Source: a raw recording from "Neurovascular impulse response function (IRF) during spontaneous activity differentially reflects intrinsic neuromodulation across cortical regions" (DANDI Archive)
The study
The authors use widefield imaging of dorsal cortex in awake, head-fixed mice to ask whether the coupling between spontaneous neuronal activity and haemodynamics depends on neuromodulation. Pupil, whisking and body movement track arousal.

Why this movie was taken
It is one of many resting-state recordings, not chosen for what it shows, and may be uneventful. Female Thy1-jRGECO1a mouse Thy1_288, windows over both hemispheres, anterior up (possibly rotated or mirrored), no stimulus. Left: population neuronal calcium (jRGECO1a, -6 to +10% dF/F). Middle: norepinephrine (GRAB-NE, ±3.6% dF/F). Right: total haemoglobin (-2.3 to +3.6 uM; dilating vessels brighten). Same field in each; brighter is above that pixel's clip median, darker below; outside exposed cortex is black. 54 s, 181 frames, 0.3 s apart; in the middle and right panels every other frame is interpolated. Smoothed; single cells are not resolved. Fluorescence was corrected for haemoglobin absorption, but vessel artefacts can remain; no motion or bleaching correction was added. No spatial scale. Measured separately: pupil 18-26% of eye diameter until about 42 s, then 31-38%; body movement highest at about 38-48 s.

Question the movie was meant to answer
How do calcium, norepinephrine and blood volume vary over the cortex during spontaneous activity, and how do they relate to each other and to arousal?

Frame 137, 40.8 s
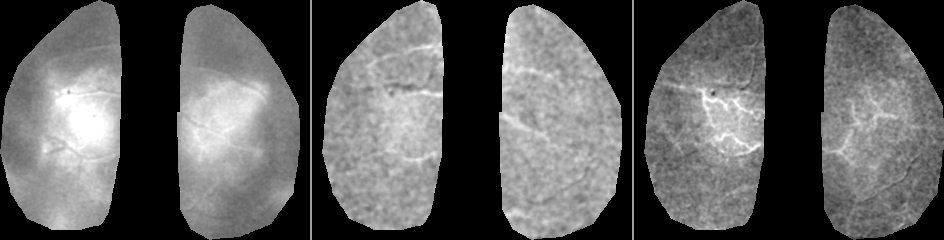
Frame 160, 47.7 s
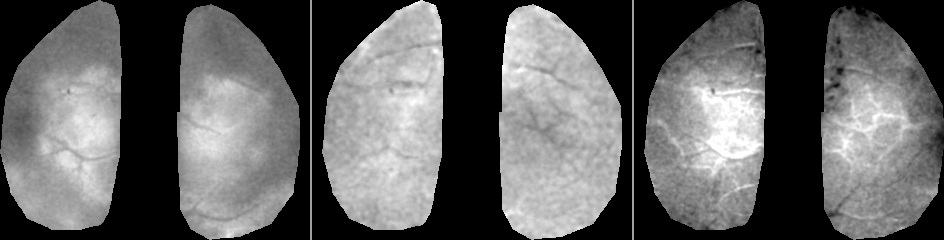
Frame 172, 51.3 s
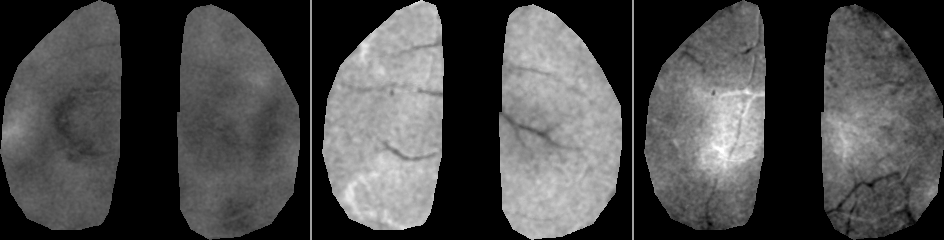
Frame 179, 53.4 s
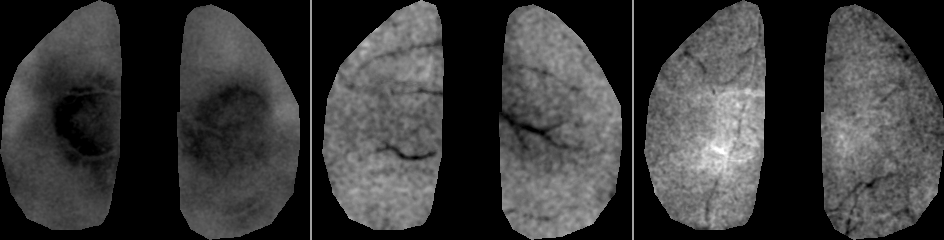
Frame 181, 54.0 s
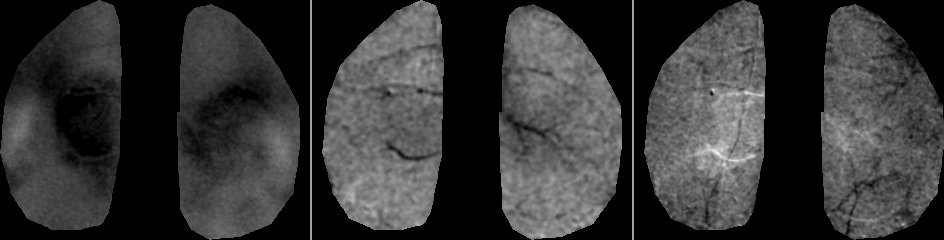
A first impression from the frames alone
GRAB-NE carries a local medial component, and its sign can differ between hemispheres. Seen: GRAB-NE is not only a cortex-wide signal. One medial territory brightens locally at 39.9, 40.8 and 41.4 s (a faint version at 6.0 s), over active neurons and where blood volume is high. At 41.4 s the opposite medial cortex is instead dark and mottled, although its calcium and blood volume are also raised. At 47.7 s that side has a dark branching pattern, and by 53.4 s both medial territories darken over the calcium lull. Inference: uniform locus coeruleus release does not predict this. Candidates are release or clearance shaped by local activity, over- or under-correction for haemoglobin that differs by side, or jRGECO1a leaking into the green channel. The opposite signs make a single uniform cause unlikely.

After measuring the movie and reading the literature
Apparent local norepinephrine patch is probably mostly optical
In one episode of one recording, a patch of mouse cortex seems to gain norepinephrine on one side and lag behind on the other, but its fast part is an instant faint copy of the calcium signal (seen in 4 of 5 recordings) and the side difference goes with blood volume, so the movie does not show local norepinephrine release, although the decisive control is missing.

Two tests that would settle the cause could not be run: an inert green sensor in a jRGECO1a mouse, and a refit of the haemoglobin correction. The causes below are therefore inferred.

Norepinephrine reaches cortex through widely branching locus coeruleus axons, so a territory that brightens on one side while its mirror lags would be unexpected. The contrast is there, in one late episode of 1 of 4 two-hemisphere GRAB-NE movies. Relative to its hemisphere, the left medial territory rises 0.51% at 39.5-41.7 s and 0.74% at 43-46 s. The right stays near zero and reaches -0.51% at 46.5-49.5 s, also with a stricter reference. 'Opposite sign' is relative: around 47.7 s the right territory is above its own median, only less bright than its surround. It is truly dark at one sample (41.4 s) and at 53-54 s, when both sides are.

The fast part copies calcium. With blood volume as covariate, GRAB changes follow local calcium at zero lag, 0.087 left and 0.100 right, about three times the largest time-shifted control. The term exceeds its controls in 7 of 9 hemispheres, 4 of 5 movies and 3 of 4 mice, but is not established in Thy1_335. One left hemisphere also has a positive term at 0.6 s, as a slower sensor would give, and Thy1_307 has negative delayed terms. A microscope with the same channels has 3-9% jRGECO1a light under 470-nm excitation, left uncorrected. Such a leak would explain about half of the left brightening at 43-46 s; the remainder, +0.39%, scales with the global signal, as regional sensor gain would.

The difference between sides looks vascular. Right dark branches lie on blood-volume branches in two windows (r -0.43, -0.36), while left vessels are bright (+0.46, +0.42). The medial haemoglobin coefficient differs between sides in 3 of 4 movies, larger on the right in both of this mouse's and on the left in Thy1_332. This suits animal-specific optics. Against it, the right coefficient is positive before 38 s, the deficit outlasts the blood-volume peak, the vessel-scale split is weak in the second movie, and the mutant sensor's coefficients are positive on both sides. A single fixed correction error is not enough; oxygenation, absent from the movie, is a candidate.

The first reader's description holds for this episode, its list of candidates included the favoured ones, and no uniform single cause fits. What the nearest paper (PMC11177117) leaves as new is small: two contaminations may together mimic a left-right norepinephrine difference. Local norepinephrine remains possible, about 15% for an appreciable part, but is not shown.

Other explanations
A. Real local norepinephrine for an appreciable part: about 15%. For: subtracting 0.085 x calcium leaves +0.39% left at 43-46 s (quiet s.d. 0.13) and -0.73% right at 46.5-49.5 s (s.d. 0.18); one hemisphere has a delayed calcium term. Against: 8 of 9 hemispheres have no positive delayed term of that size; left remainder scales with global GRAB (R2 0.55); dark branches lie on vessels.
B. Regional sensor gain multiplying a uniform signal: about 50% as a contributor on the left. Cannot by itself give the right deficit while global GRAB is high unless gain is lower there, and the right was not lower at 0-20 s (remainder +0.21).
C. Haemoglobin error alone: about 8%. Does not explain a zero-lag calcium term that persists with HbT as covariate.
D. Crosstalk alone: about 5%. Cannot give a right deficit during raised calcium.
E. Brain motion: adds vessel edges in single frames (movement highest at 38-48 s, inferred); about 5% as main cause of a contrast lasting over 10 s.
F. Fast local norepinephrine synchronous with calcium: about 5%, part of A; a sensor that decays over seconds (general knowledge) should add positive later terms.

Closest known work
Nearest, PMC11177117 (opened): one-camera widefield microscope, 470/565 nm excitation, 525/625 nm reflectance; jRGECO1a gives 3-9% of 470-nm-excited signal, left uncorrected. Same: indicator, channels, size, zero-lag signature. Different: GRAB-ACh, curved crystal-skull window. It proposes the missing control (mutant or EGFP with jRGECO1a). What is left as new here: only that the two contaminations can add up to an apparent left-right sign difference in one GRAB-NE episode.
PMC12119086 (opened): inert GFP and widefield GRAB-NE1m responses resemble each other, are haemodynamic and differ by region. Different: no side-dependent sign seen in the passages read.
PMC10238096 (opened): noradrenergic axons share a global state signal with some heterogeneity; axons imaged together were in one hemisphere.
PMC11134306 (opened): two-photon norepinephrine fields of 15 um radius decouple from the global field; far smaller scale.
PMC10661869 (not openable): lead only.

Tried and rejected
One constant calcium + HbT model for both sides: rejected, pooled HbT +0.05 left and -0.29 right. Stable right HbT coefficient: rejected. Reference choice (bright front corner of the right hemisphere) as cause of the right deficit: rejected, it survives medians without the front 30%. HbT coupling as cause of the zero-lag calcium term: rejected in 7 of 9 hemispheres. Mutant showing the same opposite signs: not found; left and right contrasts correlate at 0.74, though residual s.d. 0.33/0.26 approaches the 0.34/0.36 here. That mouse lacks jRGECO1a, so it tests neither crosstalk nor this episode.
Processing: frame interpolation cannot be the cause (real samples only). Median subtraction shifts each pixel's zero, so absolute 'dark' depends on the excerpt, but it cannot create opposite changes within it. Smoothing (0.8-1.5 px) is far below the size of the territory. Subtracting a hemisphere mean makes contrast signs relative. The authors' haemoglobin correction could have produced the side difference; shared correction noise could add zero-lag coupling between panels, though the term survives an HbT covariate and broad smoothing. A first script gave no output and was rerun at half resolution.

